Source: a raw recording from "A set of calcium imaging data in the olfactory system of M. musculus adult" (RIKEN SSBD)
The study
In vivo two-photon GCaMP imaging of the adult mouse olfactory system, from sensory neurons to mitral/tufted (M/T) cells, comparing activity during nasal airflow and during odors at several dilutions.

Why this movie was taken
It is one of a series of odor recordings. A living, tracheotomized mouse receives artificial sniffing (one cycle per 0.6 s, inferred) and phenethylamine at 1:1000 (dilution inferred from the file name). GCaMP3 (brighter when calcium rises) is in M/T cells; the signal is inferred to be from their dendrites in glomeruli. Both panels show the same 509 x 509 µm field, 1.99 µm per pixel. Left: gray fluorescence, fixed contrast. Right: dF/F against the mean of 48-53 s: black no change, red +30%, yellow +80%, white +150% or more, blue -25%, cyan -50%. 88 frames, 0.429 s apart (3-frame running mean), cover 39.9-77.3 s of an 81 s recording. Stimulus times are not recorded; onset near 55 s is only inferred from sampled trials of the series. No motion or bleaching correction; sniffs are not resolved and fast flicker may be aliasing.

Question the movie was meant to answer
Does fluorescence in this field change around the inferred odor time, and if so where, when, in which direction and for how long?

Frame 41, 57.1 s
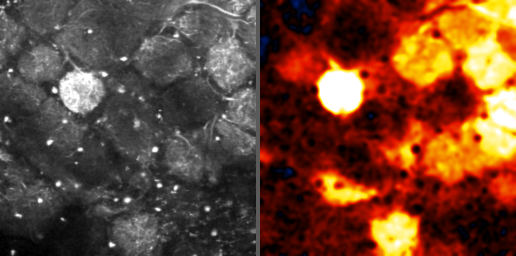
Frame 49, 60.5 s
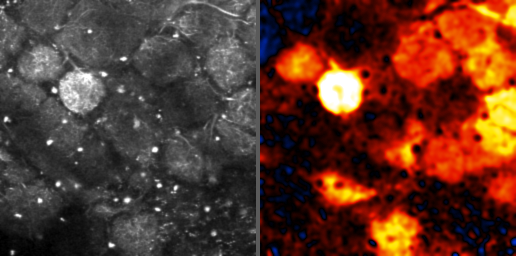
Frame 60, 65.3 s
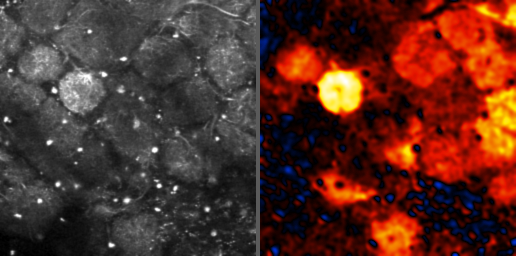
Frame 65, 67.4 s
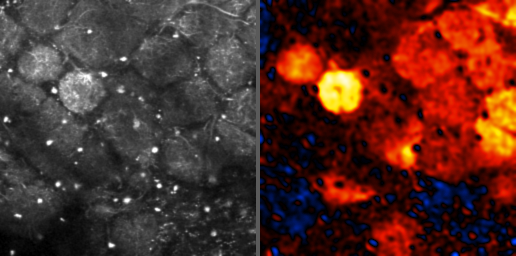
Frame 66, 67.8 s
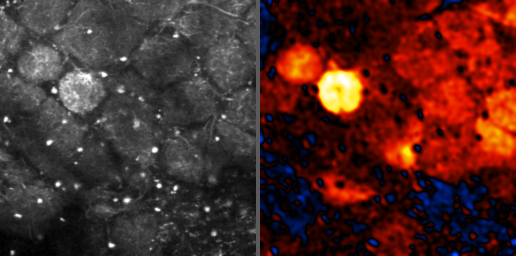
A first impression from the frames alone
Possible suppression during odor followed by sustained odor-off excitation in the same glomerulus. Seen: the corner patch that lies about 4-6% below reference at 56.7-61 s appears to overlap the glomerulus that later rises to 10-15% from about 68.3 s and stays raised to the end. The earlier notes treated these as separate and called the glomerulus silent during odor. Inference: M/T cells inhibited early in the odor could be released or rebound when it clears, or a different receptor could respond to renewed clean airflow. The suppression shrinks before the off-rise and is close to pre-odor flicker, so the first half is uncertain. The persistent off-rise is firmer.

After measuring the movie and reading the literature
One glomerulus brightens when the odor ends
In a mouse given the odor phenethylamine, one small relay unit of the smell center brightened when the odor apparently ended and stayed bright for at least nine seconds in 3 of 3 trials, after a slight dimming during the odor that was clear in only 2 of the 3.

Two of the reader's doubts can be settled; the proposed cause cannot. Blank air, other odor durations, glutamate or sensory-axon imaging and recorded stimulus times are all missing.

The firmest result is the rise. In 3 of 3 trials the upper-left glomerulus exceeds its pre-odor maximum at 67.8 s and stays above it for all 23 remaining frames. The mean rise is 11 to 15%. It starts as odor-driven glomeruli fall, within the timing limit set by the 3-frame running mean. Bright specks dim instead of brightening, and the measured 0.22-0.28 pixel shift predicts changes of at most 0.4%. Focus, motion, bleaching or averaging could not have produced it.

The dip is real in the average but weak. In trials 3 and 2 nearly all odor windows (17/17, 16/17) lie below every pre-odor window; in trial 1 only 10/17 do, and the signal was already low before the odor. Specks dim by a similar amount, so slow optical dimming may contribute. Two facts favor neural suppression. Only 7 of 334 test discs dim consistently, all in this glomerulus or the left-edge one. And flicker falls below 60% of its pre-odor size in 3/3 trials in only 2 of 334 discs, both here. Milder flicker drops occur elsewhere. I infer that airflow-driven activity, aliased by the slow scan, is reduced; sniff times were not recorded.

Both phases are in one glomerulus: 99-100% of the dimmed corner pixels lie inside the later bright patch.

That suppression causes the rise is not shown. The left-edge glomerulus dims more, in 3/3 trials, and never rises above baseline. A plateau of nine seconds also outlasts a brief membrane rebound. I prefer release from network inhibition combined with airflow input particular to this glomerulus, but only at about 45%. Sensory-neuron inhibition with recovery remains strong, since suppressed M/T calcium is nearly always accompanied by suppressed glutamate in published work (PMC8059884). A response to renewed clean air or a flow change is also open.

The phenomenon is of a known kind. PMC3578271 reports inhibited and off responses around mouse glomeruli, off responses in 2% of responding regions, and rebound firing in 4 of 7 inhibited neurons. What is left here is a long plateau in presumed M/T tufts of one glomerulus, next to one dimmed glomerulus that does not rebound. The probable source paper could not be read, so it may already plot these traces. Three repeats in one field, presumably one mouse, support no claim about other glomeruli or animals.

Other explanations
1. Sensory-neuron inhibition by the odor, with recovery or overshoot at its end (about 25%). For: specific to a glomerulus. Published suppression of M/T calcium nearly always accompanies suppressed glutamate (PMC8059884). Decisive test (axon or glutamate imaging) cannot be run.
2. Response to valve switch, renewed clean air or flow change, unrelated to the dip (about 20%). For: no blanks, stimulus times inferred, left-edge glomerulus dims without rebound. Against: no positive transient at the inferred odor-on switch, though a one-way flow change is not excluded.
3. Brief intrinsic rebound as sole cause (about 5%): plateau of at least 9 s argues against.
4. Artefact (rise about 3%, dip alone about 20%). A repeatable sideways shift of 0.22-0.28 px appears in odor and off periods in 3/3 trials, but shifting the mean image by 0.4 px changes the core by at most 0.4%. Unsaturated specks dim by 0.8-2.7% during odor and 2.1-4.9% at off, the same size as the dip; slow focus, bleaching or blood-volume dimming could thus contribute to the dip. It cannot make the rise, which has opposite sign. The flicker drop and 7-of-334 specificity argue against it as the whole dip.
5. Spill-over from neighbors: positive during odor, so it masks the dip; the rise occurs while neighbors fall and exceeds the adjoining gap (+4 to +7%).
6. Dip and rise in different glomeruli: rejected.

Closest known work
PMC3578271 (opened): nearest. Calcium imaging around mouse glomeruli in vivo; of 91 responding glomerular regions 87% ON, 11% INHIBITED, 2% OFF; OFF cells followed offset over three durations; 4 of 7 inhibited neurons fired above pre-stimulus level after the odor. Same: dimming, offset response, rebound after inhibition. Differs: mostly juxtaglomerular cell bodies with injected dyes, pulses typically 2 s. Left as new: a plateau of at least 9 s after an odor of about 12 s, in presumed M/T tufts of 1 glomerulus, beside 1 dimmed glomerulus without rebound.
PMC8059884 (opened): suppressed M/T calcium nearly always with suppressed glutamate; no long off plateau in passages read.
PMC6397952 (opened): some M/T cells respond to concentration decrements; single-cell spiking, not tufts.
PMC11908152 (opened): suppressed M/T glomeruli, more suppression with more excitation elsewhere; no off excitation in passages read.
PMC13116878 (opened): basal, partly airflow-driven glomerular activity permits graded decreases.
PMC5719977 (opened): history-dependent mitral responses; no matching off response in passages read.
PMC7335155 (abstract only): odor antagonism in sensory neurons.

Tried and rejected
Rejected: separate glomeruli; registration shift as cause of dip or rise; dimming or saturation as cause of the rise; suppression alone as sufficient for rebound.
Went against my reading: trial 1's dip begins before the odor and only 10/17 windows clear noise; specks dim as much as the dip; flicker also falls, less, in other glomeruli. My earlier statement that control flicker barely changes was selective and is narrowed.
Other off-time brightening: a glomerulus near (197,92) brightens in 3/3 but was already positive during odor and varies (+13, +24, +49% at 68-69 s in trials 1, 2, 3). A weak dip-then-rise disc near (22,176) (dip 0.1-1.2 SD, rise 2.0-3.3 SD) was not pursued, so uniqueness is not claimed.

